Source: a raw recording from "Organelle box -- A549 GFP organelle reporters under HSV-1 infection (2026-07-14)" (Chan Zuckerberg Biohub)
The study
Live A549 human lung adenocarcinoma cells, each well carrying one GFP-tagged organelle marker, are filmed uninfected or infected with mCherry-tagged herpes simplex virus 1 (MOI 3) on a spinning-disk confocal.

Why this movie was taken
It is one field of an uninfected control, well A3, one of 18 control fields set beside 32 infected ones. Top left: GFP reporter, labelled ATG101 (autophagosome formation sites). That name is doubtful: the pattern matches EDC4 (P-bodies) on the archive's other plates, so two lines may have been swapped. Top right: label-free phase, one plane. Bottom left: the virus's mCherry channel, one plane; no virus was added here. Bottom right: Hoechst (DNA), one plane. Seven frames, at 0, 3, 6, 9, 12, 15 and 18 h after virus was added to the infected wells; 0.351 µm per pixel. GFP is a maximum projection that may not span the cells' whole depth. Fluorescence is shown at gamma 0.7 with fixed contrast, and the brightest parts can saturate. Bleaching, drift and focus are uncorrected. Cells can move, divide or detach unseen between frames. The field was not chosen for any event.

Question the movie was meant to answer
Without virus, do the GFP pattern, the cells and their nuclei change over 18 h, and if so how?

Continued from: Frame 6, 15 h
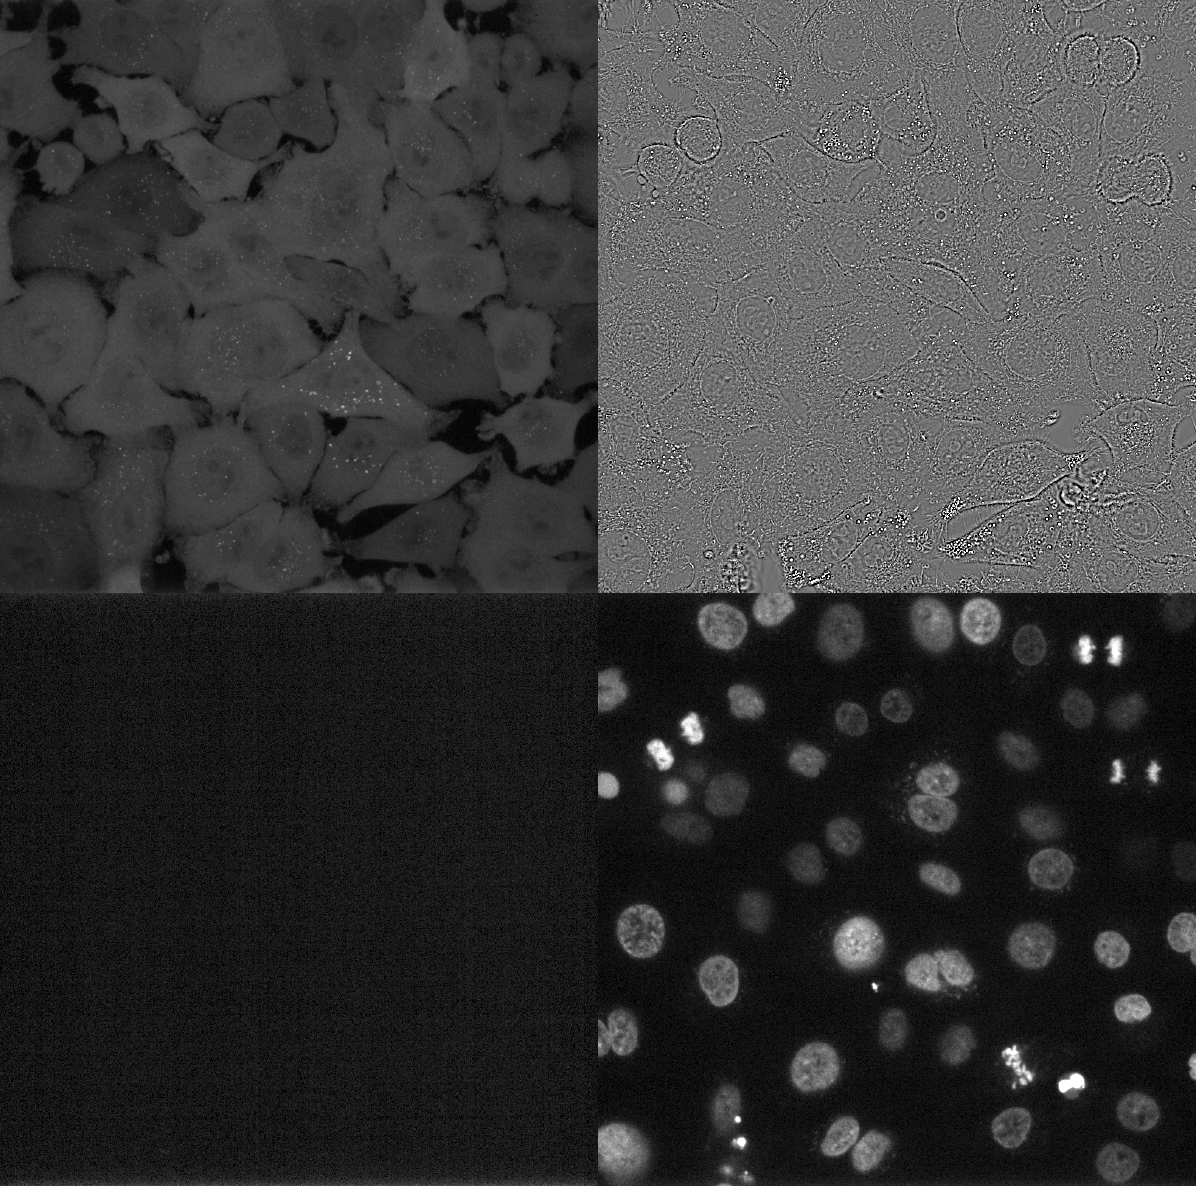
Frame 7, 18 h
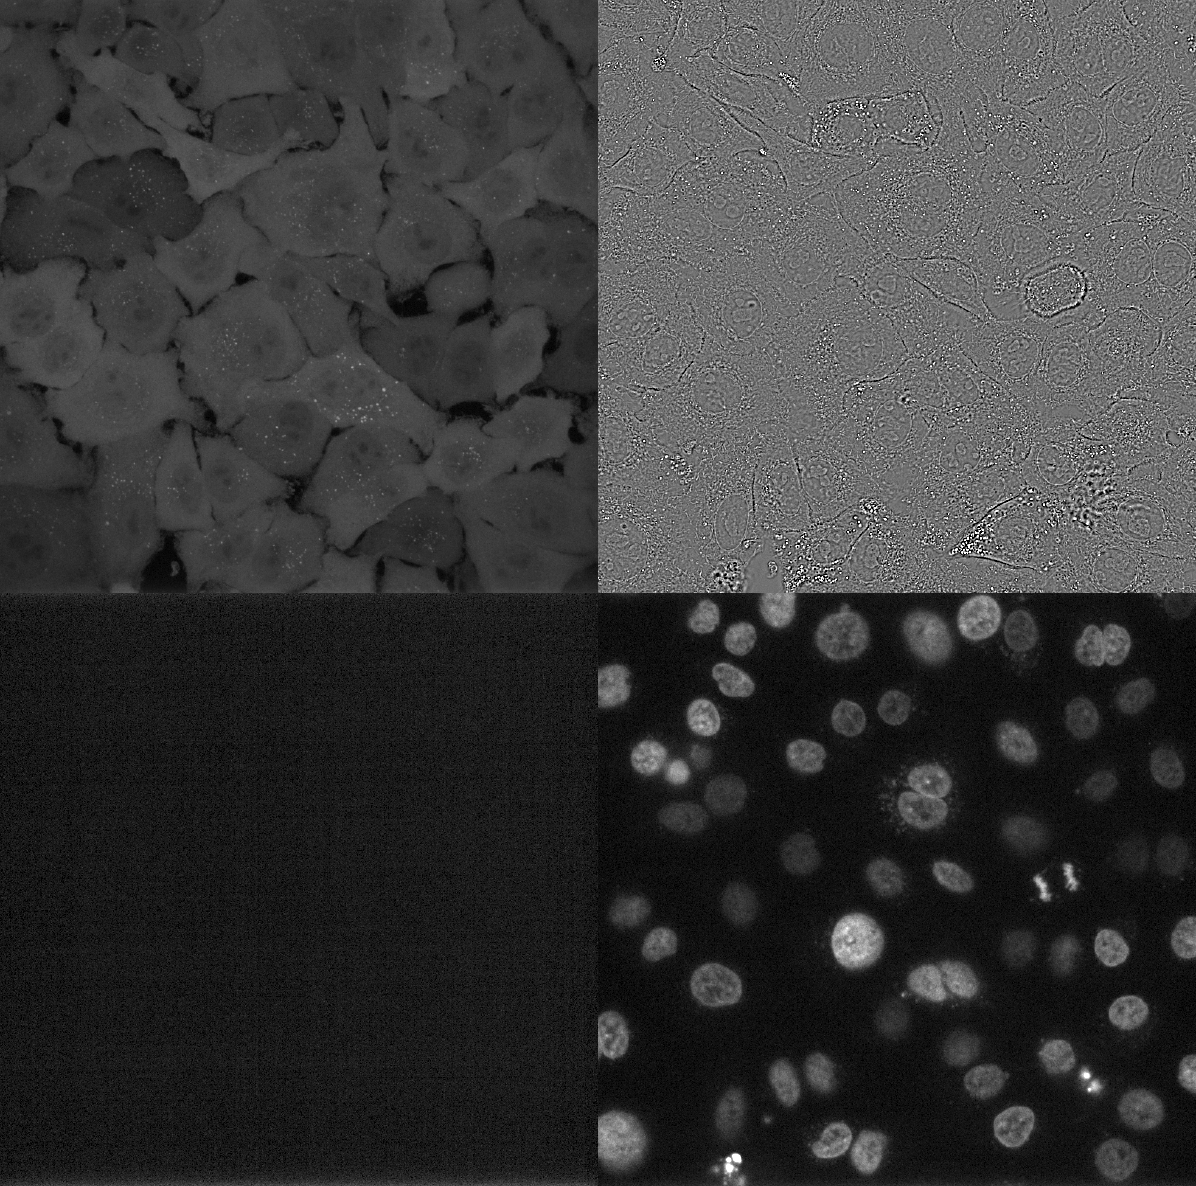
Proliferation carries on to the end, and cells now cover about 95% of the field. All three dividing cells from 15 h have produced paired interphase nuclei, and the upper-left and right-edge sisters have already flattened and moved apart. The scattered chromatin at the lower right has also given way to two intact nuclei on either side of its former site, so it was most likely prometaphase, not the apoptosis I left open. Four other nuclei have each been replaced by two smaller ones, and a newly rounded cell right of centre is in anaphase with weak puncta in an otherwise uniform pool. The two nuclei at the left now lie in separately bounded cells, so that cytokinesis did succeed despite its misshapen daughter nuclei.

The daughters of the lower-right division both have puncta, clearest in the right-hand one. As their parent still showed puncta at 15 h, these need not be new. The central cell with two abutting nuclei keeps coarse puncta without dividing. Mitotic cells here range from nearly diffuse to visibly punctate, so the cell-cycle behaviour identifies neither P-bodies nor ATG101 sites.

Without virus, then, cells crowd and divide, with a few deaths; puncta dropped sharply in the first hours, then partly and unevenly returned.

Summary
Uninfected A549 cells cycle, spread and crowd together. Nuclei rise from just over 40 at 0 h to about 60 at 18 h, though migration across the field edge also counts. Cells cover about 55% of the field at 0 h, 78% at 6 h and 95% at 18 h. Mitotic cells appear at 0, 3, 12, 15 and 18 h, and small nuclear pairs reveal other divisions between frames. A few condensed or fragmented DNA bodies mark probable deaths.

The GFP reporter divides between a diffuse pool and puncta. Puncta standing out from the local pool fall about fourfold in the first three hours, reach a low at 6–9 h, then recover to roughly 40% of the starting number (about a quarter per cell area). The diffuse pool behaves differently: it dims by a third to 6 h, jumps 40% across the field at 9 h and is back near its starting level by 12 h. Mitotic cells vary: the 0 h metaphase cell and the 15 h prometaphase cell are clearly punctate, others nearly diffuse. P-bodies marked by Dcp1a disassemble around mitotic entry and re-form afterwards [PMC3534667], so this is not clear support for EDC4, and ATG101 is not excluded. The left and top pairs both end as separately bounded cells, so neither was a failed cytokinesis.

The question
Largely answered for cells and nuclei. Without virus, cells spread and crowd (0, 6, 18 h), nuclei multiply through division (12, 15, 18 h), and a few cells die (3, 6, 12 h). Most interphase nuclei keep an intact, textured appearance, and mCherry stays at background. Puncta also change: a sharp early loss, then partial, uneven recovery that does not restore the 0 h level. Three other control fields, from this well and another, show the same early loss, so it is not peculiar to this field. Bleaching is not its main cause, because puncta fell far more than the pool and the pool recovered. Field-wide brightness steps, which come at different times in two fields of this well, probably reflect focus or illumination, so diffuse intensity should not be read as protein level. Real dissolution is likely in the first three hours but its cause is unknown. The movie cannot identify the reporter.

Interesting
1. Puncta are most abundant at 0 h, when cells are also retracted, and fade as they spread. An infected field shows an early fall too, before its mCherry rises, so a shared handling stress may promote condensates (or, if this is ATG101, brief autophagy initiation). The coincidence is clear; the cause is uncertain. Compare rested and freshly handled wells, with full-depth stacks and minimal illumination.

2. Hoechst-positive specks surround the touching nuclei above the centre from the start, and fainter ones surround several other nuclei. Their number changes little; they are brightest at 18 h, which focus could explain. They could be mitochondrial nucleoids, dye in lysosomes, DNA debris or mycoplasma. Test with TFAM, anti-DNA and lysosome labels, plus mycoplasma PCR.

3. Those touching nuclei and the abutting pair in the coarse-punctate central cell persist throughout, with no division seen while neighbours divide. They may be binucleate cells paused by p53, which is wild-type in A549 [PMC6835885], or simply slow or overlapping cells. Confidence is low. Use membrane labelling, EdU, p21 staining and longer tracking, and compare puncta in mononucleate neighbours.

